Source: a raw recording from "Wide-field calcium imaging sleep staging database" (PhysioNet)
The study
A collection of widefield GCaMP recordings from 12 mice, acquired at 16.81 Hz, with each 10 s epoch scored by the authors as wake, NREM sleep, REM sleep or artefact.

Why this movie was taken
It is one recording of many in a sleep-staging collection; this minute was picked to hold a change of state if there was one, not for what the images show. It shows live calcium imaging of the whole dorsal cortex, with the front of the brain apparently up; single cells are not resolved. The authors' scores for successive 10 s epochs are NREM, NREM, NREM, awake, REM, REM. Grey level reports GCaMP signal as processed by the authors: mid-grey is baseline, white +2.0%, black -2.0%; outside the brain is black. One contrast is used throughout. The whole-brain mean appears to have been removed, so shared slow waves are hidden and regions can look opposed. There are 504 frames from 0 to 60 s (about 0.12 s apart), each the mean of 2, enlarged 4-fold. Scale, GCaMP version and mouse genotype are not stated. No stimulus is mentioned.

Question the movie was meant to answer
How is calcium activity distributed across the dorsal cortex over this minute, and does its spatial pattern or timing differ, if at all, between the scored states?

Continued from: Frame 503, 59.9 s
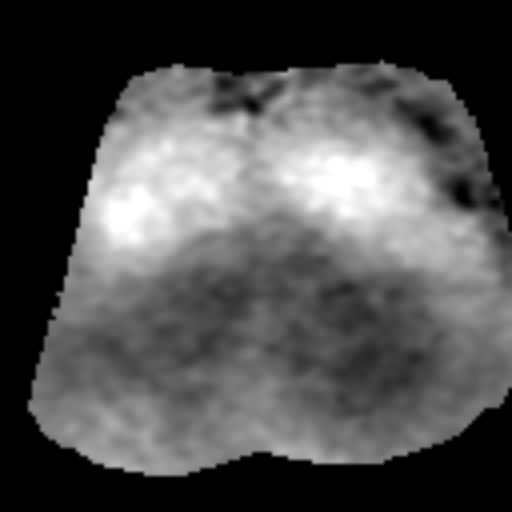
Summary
GCaMP reports the summed calcium of many cortical neurons, which callosal and thalamocortical connections probably coordinate across the hemispheres. In scored NREM (0-30 s), cortex cycles through a few bilateral configurations. Visual, retrosplenial and parietal territories are raised at 0 s. From about 10 s, paired posterior somatosensory-parietal centres dominate, pausing near 15.7 s and returning by 17.1 s. Visual cortex drops on both sides at 18.5-19.3 s, and anterior sensorimotor cortex rises at 23.7-26.5 s, still in NREM. Patterns mostly strengthen and fade in place, although a fast travelling wave would be hard to detect here.

In scored waking (30-40 s), the parietal centres persist while visual cortex falls to about -2% and anterior sensorimotor activity strengthens, peaking at 35.5-36.9 s and fading by 39.2 s. In scored REM, regional differences first shrink (41.5 s), then activity moves forward. A burst at 46.5-47.9 s gives way to a reversed map by 48.9 s, with anterior sensorimotor cortex high and parietal cortex low. That map peaks near 56 s, relaxes by 57.7 s and is rebuilt by 59.5 s.

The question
The movie answers this partly. The maps differ over the minute but do not sort by score. The waking map closely matches the NREM map before it (correlation 0.92), no abrupt change marks 30 or 40 s, and the main reversal falls inside REM, with similarity to the NREM map crossing zero at about 49 s. Other recordings of this mouse argue against a REM signature: similar anterior-high maps appear there in scored waking and NREM (correlations up to 0.8), and its one other REM epoch looks different (0.1). Timing differs modestly: differences between regions fluctuating near 1 Hz are about a quarter smaller in waking and REM (0.064-0.067%) than in NREM (0.086-0.090%), as expected if slow activity weakens. In the other recordings the states overlap on this measure, so it is not a marker by itself. Mean removal hides shared slow waves, and one transition cannot separate state from movement or slow drift.

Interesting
1. *Anterior foci that differ between hemispheres.* One hemisphere repeatedly shows a compact anteromedial focus, in NREM (17.5-18.7, 24 s), waking and REM; the other rises more laterally. They may represent different body parts driven by movement, twitches or internal activity. Published widefield work reports motor cortex suppressed and retrosplenial and visual cortex most active in REM (PMC9653484), so the late map is unexpected and could include brief arousal. I am fairly sure of the pattern, unsure of the cause. Test with limb and whisker video, EMG and somatotopic mapping.

2. *Visual cortex on its own schedule.* Its lows come and go separately from motor lows, while the parietal centres barely change at 18.5-19.3 s, and are often unequal between hemispheres (30.5 s). This suggests local regulation within a global state. I am moderately sure, since mean removal contributes. Test with uncorrected-mean data and bilateral visual electrodes.

3. *Posterior midline and lateral edge.* The posterior midline rises at 37.7-42 s and again at 48.5-54.6 s, by up to about 1%. Paired patches beside it brighten in this mouse's other REM epoch, so retrosplenial activity is possible, though sinus signal is not excluded. The anterolateral edge, imaged in only one hemisphere, swings off-scale dark and bright within seconds, and similar patches occur in its waking and NREM recordings, so movement is likelier than neurons there. REM also greatly increases cortical blood volume (PMC7758068), which could leave residual absorption. Test with reflectance channels, a calcium-insensitive fluorophore and more REM episodes.

